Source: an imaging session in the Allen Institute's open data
# When the mouse quits, its visual cortex keeps following the legs

For 48 minutes a mouse watched flashing pictures and licked for water when the picture changed. Then it stopped working, abruptly. In the upper layers of its primary visual cortex, the excitatory neurons' response to a change fell to about half its former size: 40% in fluorescence and 58% in inferred firing.

That looks like a cortex losing interest, but the loss is better predicted by what the animal's legs were doing. The working mouse had met most changes at a run, and the idle mouse met most of them standing still. When it ran, the neurons responded about as strongly after it quit as before. The same pattern runs through the whole session. The picture decides which few cells fire, and how strongly they fire follows the recent past and the animal's own movements.

## The circuit and the experiment

Excitatory neurons in layer 2/3 of primary visual cortex receive visual input largely through layer 4 and pass their output to deeper layers and higher visual areas. Local inhibitory neurons keep their firing sparse, and signals related to arousal and movement adjust their sensitivity.

Here 153 of these neurons were imaged 31 times a second, 175 micrometres deep, in a patch about 350 by 400 micrometres. They carried the calcium indicator GCaMP6f, which brightens when a cell fires. The mouse, a female of nearly seven months, was head-fixed on a running disc. It had seen the same eight natural pictures in 28 earlier sessions.

A picture flashed for a quarter of a second, with half a second of grey between flashes, and repeated until another replaced it. A lick within three quarters of a second of the change earned water, and a premature lick postponed the change. The hour held 214 changes and 193 skipped flashes. Five minutes of grey screen came before and after, and the session ended with ten showings of a 30-second film.

Responses below are given as the percentage rise in fluorescence, or as firing inferred from fluorescence. The glow of the surrounding axons and dendrites (the neuropil) was subtracted, but any remainder weighs heavily in the small fluorescence averages over all cells. A "transient" is a clear calcium pulse of at least 15%. Ranges in brackets are 95% confidence intervals. All measurements come from this one session.

## 1. Running predicts the response better than engagement does

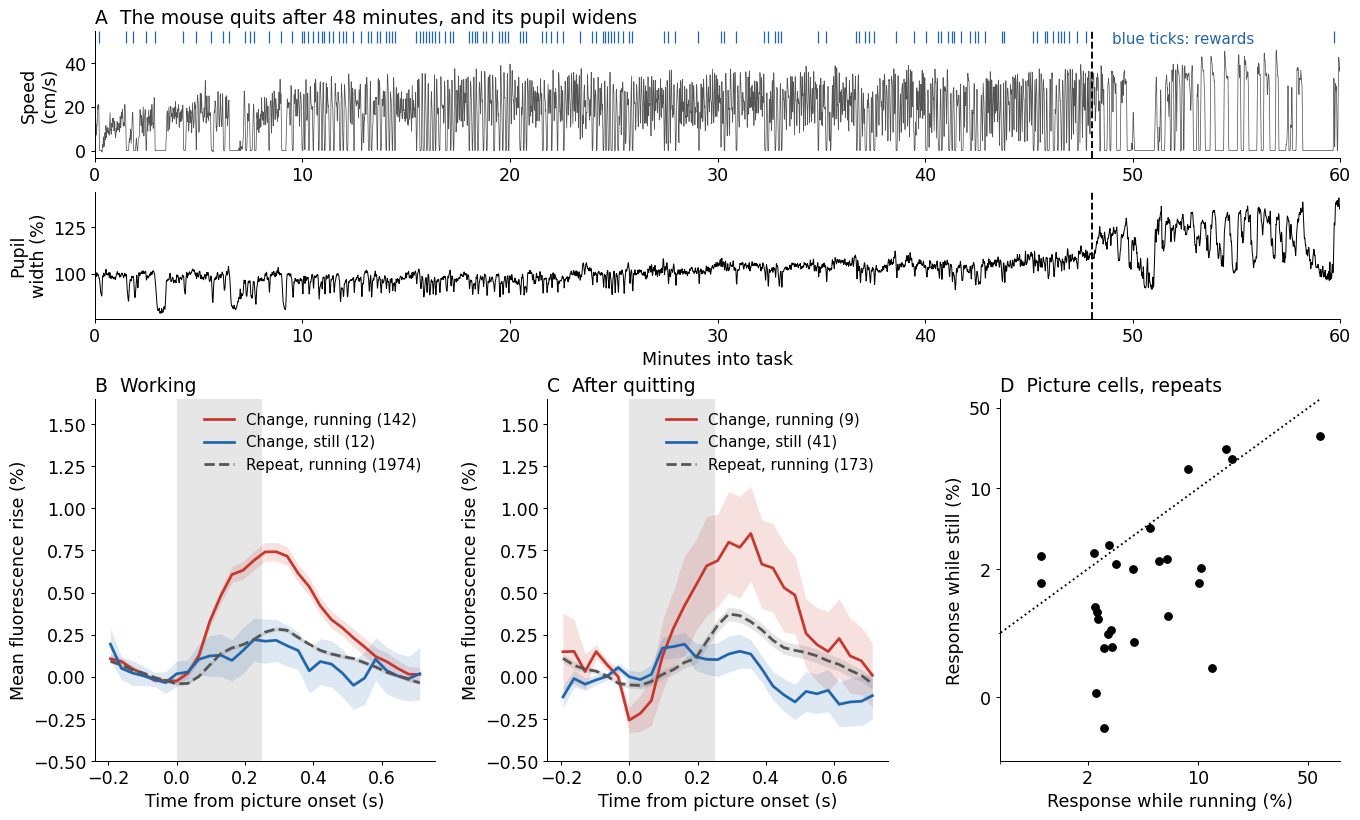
While working, the mouse caught 120 of 156 changes and licked on 5 of 24 sham changes, when the picture stayed the same, although it also licked prematurely hundreds of times. After quitting it caught 1 of 53. It did not look drowsy. During running, its pupil was 19% wider than in the last ten minutes of work. What altered was its rhythm: short sprints ending in a lick gave way to long runs and long rests.

It was running at 88% of changes before quitting and at 17% afterwards. The task itself widened that gap. The idle mouse still ran during 40% of flashes, but it touched the spout about 300 times, nearly always on the run, and these contacts tended to postpone changes until it rested.

Averaged over all cells, a change met at a run raised fluorescence by 0.68% during work (142 changes) and by 0.63% after quitting (9 changes). A change met standing still raised it by 0.17% during work (12 changes, all in brief pauses just after braking) and 0.15% afterwards (41 changes, mostly in longer rests). Overall, the still cortex gave 23% (4 to 44%) of the running response in fluorescence, and 37% (23 to 55%) in inferred firing. This effect survived allowing for pupil size, elapsed time and horizontal gaze. Running also went with a clearer message: the population identified the new picture on 81% of running changes and 60% of still ones, where chance is 12.5%.

Engagement may still matter. The nine running changes after quitting are compatible with anything from about 30 to 180% of the working response, and the mouse braked on four of them. The far more numerous repeated flashes give firmer evidence. During running, the firing they evoked after quitting was 97% (72 to 133%) of that during work. At rest it was 91% (65 to 125%), although the fluorescence rise fell to 45% (19 to 75%).

Running did not scale all cells alike. Among the 27 clearly picture-driven cells described below, the median response to repeats halved at rest. Yet one strong cell fell from 12% to 0.5%, while three other strong cells lost nothing.

Running is known to raise responses in this area and to make stimuli easier to read from them (Christensen and Pillow, 2022). One proposed route is that VIP interneurons inhibit somatostatin interneurons and so release the excitatory cells, although both kinds of interneuron become more active when a mouse runs during visual stimulation (Pakan et al., 2016). The uneven effect here would fit each cell receiving its own balance of added excitation and inhibition. That is a guess, since no interneurons were recorded.

## 2. A change evokes an early burst, and the mouse brakes just after it begins

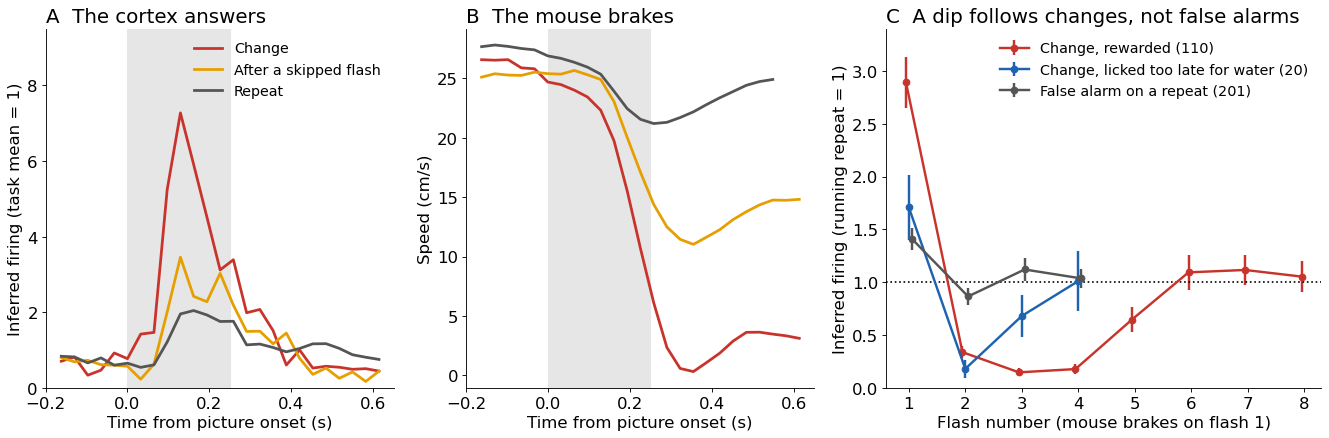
During running, a changed picture evoked 2.8 times (2.3 to 3.3) the response of a well-repeated one. Of the 27 picture-driven cells, 23 responded more to their preferred picture when it had just appeared. Firing rose from about 80 ms and peaked at about 130 ms. The first sign of braking, a slight shift of the brain, came at about 110 ms. The mouse's speed fell steeply from about 160 ms and was near zero by 320 ms. The first lick came at a median of 430 ms.

Braking was graded in the same order as the cortical response. The working mouse stopped on 14% of ordinary repeats and 94% of changes. A picture returning after a skipped flash lay in between on both counts. It evoked 1.4 times the usual firing, or twice the usual fluorescence rise, and stopped the mouse 53% of the time. The skipped flash itself stopped it once in 81 occasions.

The burst is unlikely to be a by-product of braking. Repeats on which the mouse also stopped shifted the brain almost as much, yet evoked only 0.31%, against 0.23% for other repeats and 0.68% for changes. In the first 160 ms, repeats that ended in a stop were not reliably different from the rest. These cells therefore gave little warning of false alarms.

The size of the burst did relate to prompt licking. On 30 running changes that the working mouse failed to answer in time, the response was 59% (33 to 88%) of that on answered ones, or about three quarters after allowing for the picture, the speed and the time in the session. The cells still identified the picture about as well (83% against 81%). Most of these misses were slow responses: on 20 of the 30 the mouse braked promptly but licked late.

The likely mechanism of the burst is adaptation. Inputs used by the repeated picture weaken, a new picture arrives through rested inputs, and a skipped flash allows partial recovery. A model built on depressing synapses reproduces mice's tendency to respond to the picture after an omission (Hu et al., 2021). This session fits that account without showing that these particular cells drive the brake.

## 3. After a caught change, the cells go quiet for about three seconds

Simple adaptation predicts a response that falls with each repeat and then levels off. These cells instead undershot and came back. After a change answered with a lick, the next three flashes evoked only 25% (19 to 31%) of the firing seen on later repeats during running. Firing in the grey gaps fell just as far, to 19%, so the quiet was general. By the sixth flash, 3.75 seconds after the change, firing had recovered, although the picture was still the same and mean speed was only about 6 cm/s. Further repetition cost little: beyond twenty repeats, firing was 83% (69 to 104%) of that on flashes five to twelve.

The dip coincided with stopping to drink, but stopping and licking were not enough to produce it. After about 200 false alarms, in which the mouse braked and licked at a repeat, the next flash evoked 87% (65 to 109%) of the usual firing, or 74% if the mouse was still standing. After a rewarded change it evoked 34%.

Nor was water needed to start the dip. On the 20 changes when the mouse braked but licked too late for a reward, firing on the next flash fell to 18% (4 to 38%). That dip was shorter. The mouse soon ran on, and firing was back by the fourth flash.

A change alone did little. When the mouse was running during flashes two to four, almost always after a change it had missed, firing was 94% (66 to 124%) of the later level, although fluorescence gave a lower and less certain 60%. After it quit, changes met at rest left no clear dip (83%, 57 to 117%).

The cells thus fell quiet when a real change stopped the mouse, and stayed quiet longer when it drank. One guess is that neuromodulatory drive is briefly withdrawn once the animal has found what it was watching for, and that this adds to adaptation to the new picture.

## 4. A handful of cells carries each familiar picture

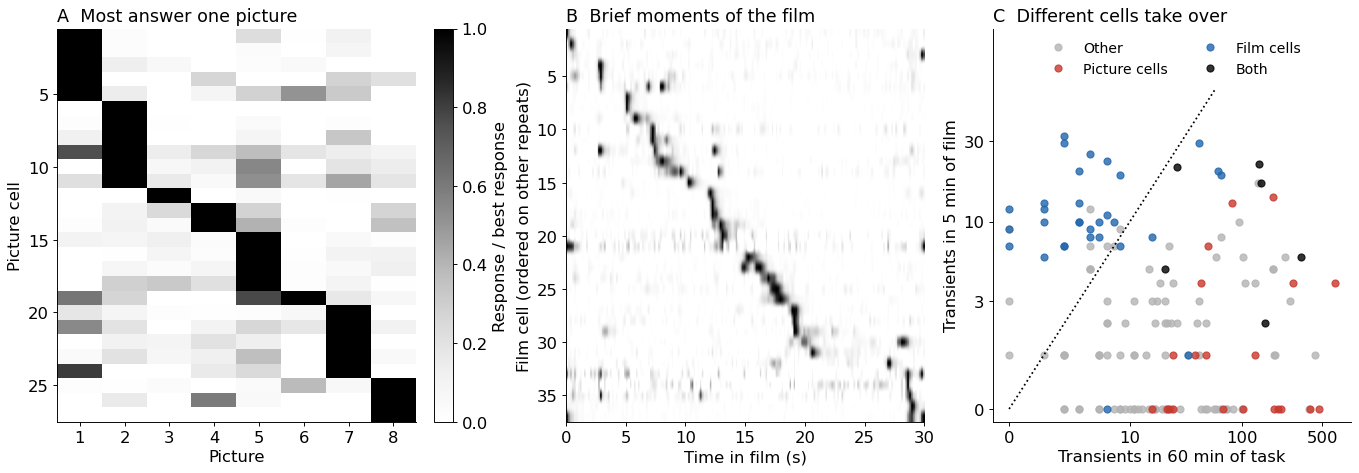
Only 27 cells (18%) responded consistently to at least one picture with a mean rise above 1.5%. No cell passed this test when flash times were scrambled. Another 43 showed consistent but tiny rises, typically 0.8%, which could be occasional spikes or leftover neuropil signal.

These 27 "picture cells" were very selective. Twenty-one passed the test for just one picture, and on independent trials the second-best picture evoked a median 21% of the best response. Twenty-three preferred the same picture early and late in the hour. They did not respond in unison: the time to half of the peak ranged from about 50 to 310 ms, with a median of 140 ms.

Most were also unreliable. The median picture cell produced a clear transient on 8% of flashes of its preferred picture, and only four cells did so on about half or more. An average repeated flash was accompanied by transients in 1.4 of the 153 cells. Fifteen cells produced 53% of all transients in the hour. Even so, the population identified the picture on 60% of held-out single flashes, and the ten strongest cells alone reached 54%.

Familiar pictures are known to recruit fewer and more selective excitatory cells than new ones (Garrett et al., 2020). A high firing threshold combined with strong inhibition would leave only the best-matched cells active. No new pictures were shown here, so the share of this sparseness that comes from training is unknown. Imaging also misses many single spikes, which makes cells look quieter than they are.

## 5. A tenth of the cells fire between the pictures

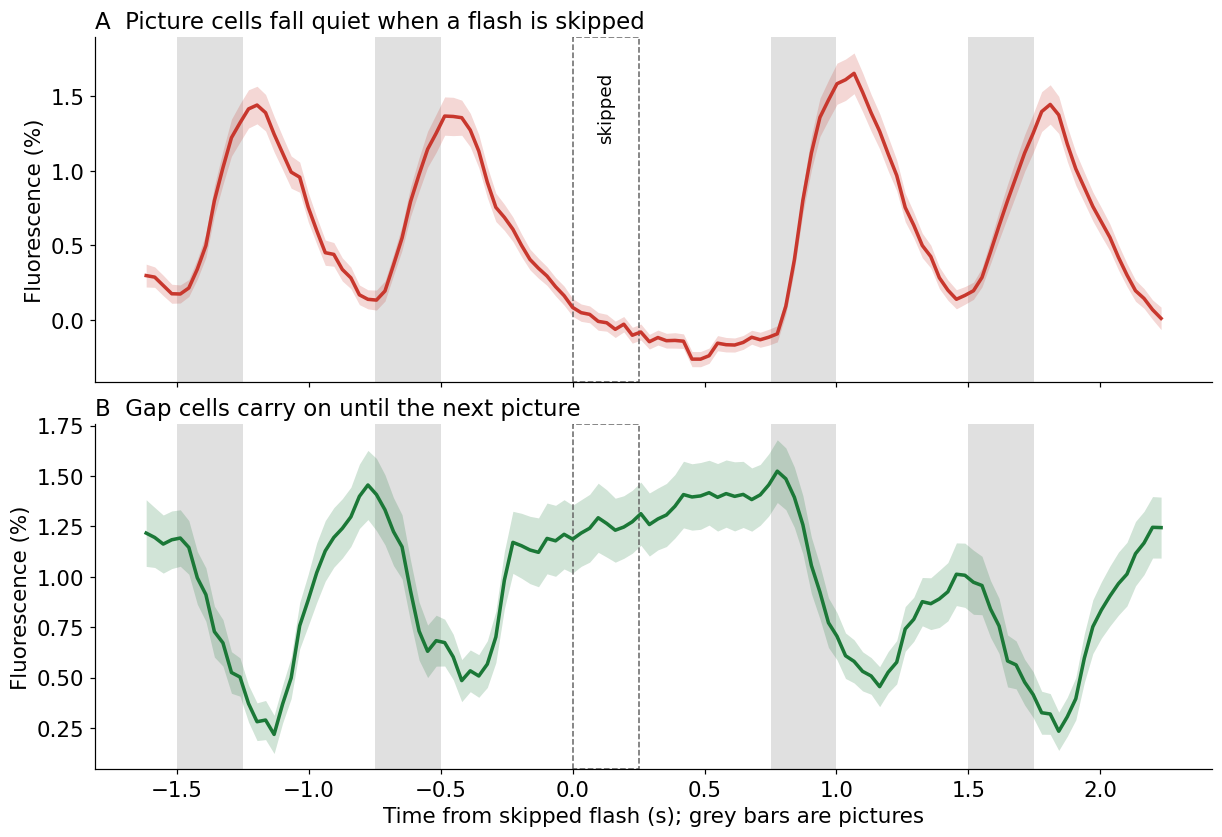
Fifteen cells (10%) had the opposite rhythm. They fired in the grey gaps and were silenced by the flashes. Scrambled timing produced at most one such cell, and only one of the fifteen was also a picture cell. On independent trials, gap cells fired during pictures at 19% of their rate in the gaps.

A cell that fires just before each flash might be predicting it. The skipped flashes argue against this. Gap cells simply carried on until the next real picture arrived. They showed no burst when the expected picture failed to appear, and their firing late in the omission was 87% of that in the preceding gap, not a reliable difference. Across all 153 cells, only one clearly increased its activity during omissions.

Gap cells were also active during the long grey periods, at about two thirds of their gap rate, when there was no rhythm to predict. Twelve of the fifteen were quieter during the film than during grey. Their alternation with the flashes persisted after the mouse quit, whether it ran or stood.

The simplest reading is that these cells are active on a blank screen and that patterned input inhibits them, with some rebound when it ends. In five of them, gap firing depended on which picture had just vanished, as expected of a true response to its offset. They differ from VIP interneurons, which ramp up further when a familiar picture is skipped (Garrett et al., 2020). They agree with electrical recordings in this task that found no distinct response at the moment of omission in visual cortex (Nitzan and Buzsáki, 2025).

## 6. The film wakes cells that the task left almost silent

Many quiet cells were capable of strong, precise firing. The film drove 37 cells (24%) reliably, meaning that their activity correlated above 0.2 between showings. The typical one was above half its peak for only 0.7 seconds of the 30. Twenty-four of the 37 produced more transients in five minutes of film than in the entire hour of the task.

The median film cell gave 5 transients in the task and 10 in the film. The median picture cell gave 102 and 1. Six cells belonged to both groups, where chance predicts 6.5, although cells that never fired would have gone undetected and are missing from that count. Meanwhile the population's rate of transients hardly moved, from 0.96 to 0.98 per cell per minute, although total inferred firing nearly doubled. Mainly, different cells were active.

Tissue drift is unlikely to have brought these cells into view. The 34 cells that fired more in the film than in the task gave 14 transients in the task's first five minutes, 16 in its last five and 32 in the following grey period. They then gave 383 in the film.

Narrow tuning is the probable explanation. Eight still pictures sample few of the features that these neurons prefer, whereas a film offers many more, along with motion. Adaptation probably mattered too: the first showing, which followed five minutes of grey, evoked nearly twice the mean fluorescence of the later nine.

## 7. Neighbours share a little noise but no evident preference

Nearby cells were no more alike in what they preferred than distant ones. The correlation between distance and similarity of tuning was −0.02 for picture cells and 0.03 for film cells, both within chance. This fits the intermingled layout known in mouse visual cortex, although few responsive pairs were close enough to reveal very small clusters.

Flash-to-flash fluctuations were weakly shared, with a correlation of 0.047 within 25 micrometres and 0.016 beyond 200. In inferred firing the values were 0.030 and 0.008, with nearly all the excess confined to the closest pairs. Shared local input could cause this, and so could light spilling between neighbours.

## What the session adds up to

In this patch of cortex, a few interspersed and narrowly tuned cells report each familiar picture, another small group reports the blank between pictures, and many wait for something else. A change nearly triples the response during running. At rest, well over half of that change response is gone, and the cells are quietest just after a change has stopped the mouse.

Running was the animal's own choice, so it may stand in for an internal state that accompanies it. The tissue also slid about 55 micrometres sideways, probably carrying a few cells out of view, and any shift in depth is unknown. Without the 16 cells nearest that edge, the change response after quitting was a little less reduced (48% of its former size in fluorescence, 69% in firing), and the running effect was much the same. Within those limits, standing still more often when the picture changed is enough to account for the weaker change signal of the mouse that had quit.

